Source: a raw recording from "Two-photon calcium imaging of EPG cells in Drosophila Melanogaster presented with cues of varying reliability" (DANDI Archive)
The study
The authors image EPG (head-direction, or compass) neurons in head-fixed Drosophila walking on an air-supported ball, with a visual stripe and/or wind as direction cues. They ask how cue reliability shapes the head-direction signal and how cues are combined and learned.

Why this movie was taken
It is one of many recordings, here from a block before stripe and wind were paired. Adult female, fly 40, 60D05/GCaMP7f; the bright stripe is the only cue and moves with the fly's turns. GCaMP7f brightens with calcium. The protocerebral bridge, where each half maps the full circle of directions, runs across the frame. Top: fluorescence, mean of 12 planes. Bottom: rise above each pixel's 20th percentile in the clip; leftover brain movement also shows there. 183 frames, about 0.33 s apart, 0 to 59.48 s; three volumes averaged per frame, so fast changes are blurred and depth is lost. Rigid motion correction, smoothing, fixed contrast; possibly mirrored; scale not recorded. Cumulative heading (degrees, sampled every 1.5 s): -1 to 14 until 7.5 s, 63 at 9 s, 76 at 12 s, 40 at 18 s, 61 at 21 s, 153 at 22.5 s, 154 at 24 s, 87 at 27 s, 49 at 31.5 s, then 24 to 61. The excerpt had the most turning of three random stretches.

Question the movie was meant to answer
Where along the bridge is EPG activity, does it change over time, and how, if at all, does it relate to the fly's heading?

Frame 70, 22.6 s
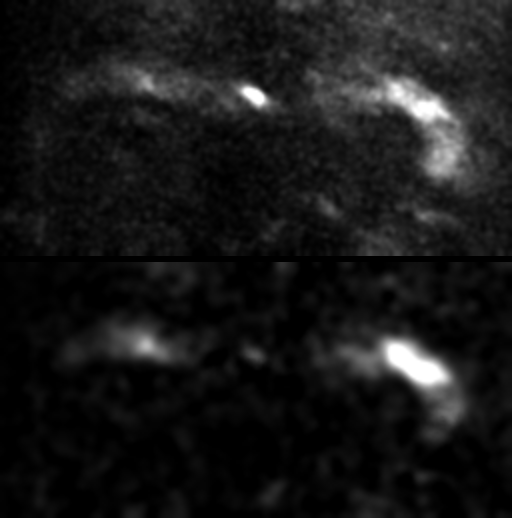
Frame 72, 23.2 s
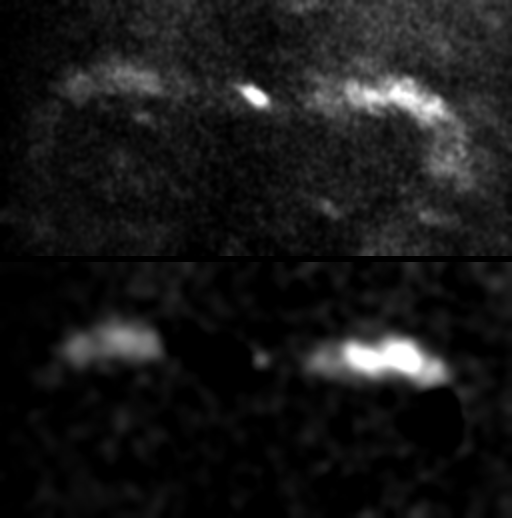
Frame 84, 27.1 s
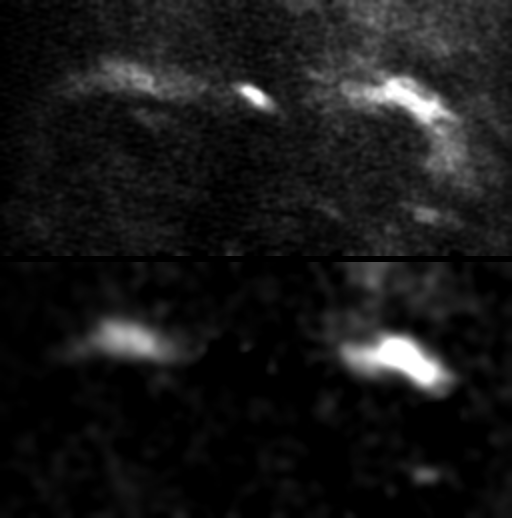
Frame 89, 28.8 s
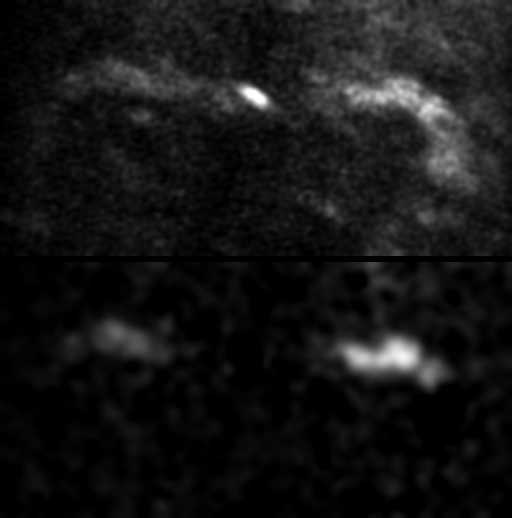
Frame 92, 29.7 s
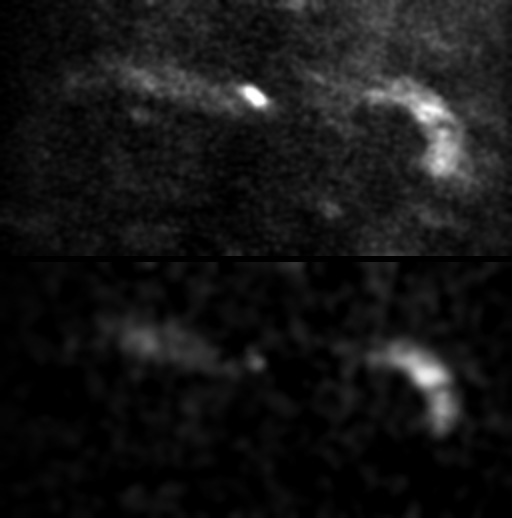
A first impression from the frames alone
Bump phase follows heading with the right sign but at roughly twice the size, so two very different headings may share one bump position. Seen in frames: high headings (about 154 degrees, 23 to 24 s) go with the brighter half's shoulder and just inside it. Middle headings (45 to 65) go with slope and outer arm, the low 40s with the seam between arm end and midline, and about 24 degrees (39 and 48 s) with the glomeruli between midline and shoulder. Ordered this way, about 130 degrees of heading takes the bump around most of the ring. Heading near zero at 0.0 s also finds it at the shoulder, close to its place at 153 degrees. Earlier analysis in the notes gives 22 of 26 larger heading changes with the expected sign and an overall slope near two. Established: with a single stripe the bump normally tracks heading close to one-to-one. Inference: angular path integration may be over-driven (strong PEN input), or the visual map may be stretched or uneven, making the compass ambiguous. Poor stripe anchoring plus drift is the main alternative. The large turn at 22 s moved the bump only about as far as the fly, so gain may depend on position or turn size.

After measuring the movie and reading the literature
One fly's compass overshoots its small turns
In two one-minute recordings of a single fly, the brain's compass signal moved about twice as far as the fly's measured small turns, but simple image normalisation exaggerates the effect, and its cause and generality are untested.

EPG compass neurons carry a bump of activity, repeated in each half of the bridge, that should rotate with the fly. The first reader saw it move the right way in fly 40 but about twice as far as the fly, and proposed over-driven integration or a stretched map.

What cannot be tested: heading is given every 1.5 s, with no stripe trace, ball calibration or darkness, so the cause is open.

The bump and its sign are real: 19 of 20 larger heading steps agree, better than all 33 time shifts. Movement and saturation are negligible.

Processing explains part of the size. With a narrow range of headings, subtracting or dividing by each pixel's own baseline pushes the apparent bump outward. Synthetic bumps moving one-to-one returned 1.7 overall and over 2 after 30 s. The movie's lower panel has a similar subtraction. Averaging three volumes mainly blurs and would shrink fast swings; summing planes might distort the bridge arms; the excerpt was chosen for turning. These last points are inferences.

A decoder fitting baseline, amplitude and position together recovers known gains much better. It leaves fly 40 at a step slope equivalent to about 1.5 overall, 0.9-1.3 at 9-30 s and 2.2-2.7 later. Counting heading reversals by rule, 7 of 9 late ones exceed 1.5. In the same fly's later block, 9-10 of 16 do. Gain-one synthetic runs reached either median in at most 2% of cases. Against this, the later block loses the effect at zero lag (median 0.36-0.43) and its bump fit is weak, and the main clip drops to 1.2-1.35 at 0.66 s.

Other flies do not show it clearly: fly 37, 0-2 of 15 reversals, though 1 to 1.5 fits; fly 36 fits 1.0 but mostly from stationary headings; flies 30 and 45 are uninformative. Flies 36 and 37 also had wind. So the claim covers one fly, two clips.

Whether gain changed during the main clip is unresolved (p 0.04-0.11), and the apparent offset shift is mostly within what wander gives. That two headings share one bump position is not shown: it rests on the first seconds, where the bump is poorly fitted.

In the passages read, the source paper scores offset variability and reports no slope. Turner-Evans et al. discuss large bump movements during small turns with PEN output blocked; an ordered overshoot without a block is what would be new.

Verdict: correct sign, exaggerated size, probable twofold overshoot in small turns of one fly, cause unknown.

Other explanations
1. Unit gain plus offset wander and decoder bias (about 0.25). For: naive slope is reproduced by gain 1; 9-30 s is compatible with 1; offset shift is compatible with wander. Against: corrected late slope p 0.007-0.027 and reversal counts.

Causes if the over-travel is real (each inferred, none tested):
2. Uneven visual map, magnified around the held course. For: larger turns 1.0-1.6 (21-24 s) and 0.2-0.5 (24-28.5 s) against 2-3 later. Against: slope near 0 at the same headings early, so a fixed map fits poorly.
3. Over-driven angular integration. For: reversible. Against: large turns not clearly doubled. No PEN data.
4. Fly-specific ball under-reading of yaw. For: seen in both recordings of one fly only. Against: the stripe moves with the measured yaw, so a stripe-locked bump would still give one. Not excluded. A rig-wide factor of two is unlikely: fly 37 reversals 0-2 of 15 above 1.5, fly 36 circular fit 1.0.
5. Unstable low-amplitude bump. For: raw bump vector 6.9 late against 12.6 and 19.3 earlier. Against: normalised amplitude is unchanged (1.01 against 0.91-0.96) and over-travel is ordered.
6. Brain movement or saturation: rejected.

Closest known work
Nearest: PMC5440168 (opened), Turner-Evans et al. 2017. Same neurons; compares bump change with heading change per turn, and discusses large bump movements during small turns with PEN output blocked, possibly from a weaker bump. Left as new: an unblocked fly with a bright stripe, over-travel that is ordered and reversible, seen in two recordings.

PMC5328262 (opened), Cope et al. 2017 model: 270-degree arena mapped to the whole ring (1.33-fold), map offset can change. Differs: 360-degree arena here, larger factor.

PMC9286743 (opened), Vafidis et al. 2022 model: learned integration gain; cites tracking correlations in darkness of 0.3-0.95 across flies. Differs: model, darkness.

PMC9729112 (opened by keyword): dopamine-gated plasticity; no bump gain in passages returned.

PMC12321575 (opened): source paper, offset variability, no slope found.

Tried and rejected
Z-scored decoding gave a wrong unwrap at 7.5-9 s and an opposite step correlation. Left, right and seam-masked decodes gave the same naive slopes; PCA gave higher, unstable ones. Fly 37 naive slope 1.6-2.5 fell to 0.85-0.98 in steps; its level slope stayed 1.4-1.6, partly phase creep while heading sat at -79. My first draft claimed a late-only overshoot, six of six hand-picked swings, a demonstrated offset slip, and that fly 40's later block was unusable; the rule-based counts and full-pipeline nulls did not support those and they are withdrawn.

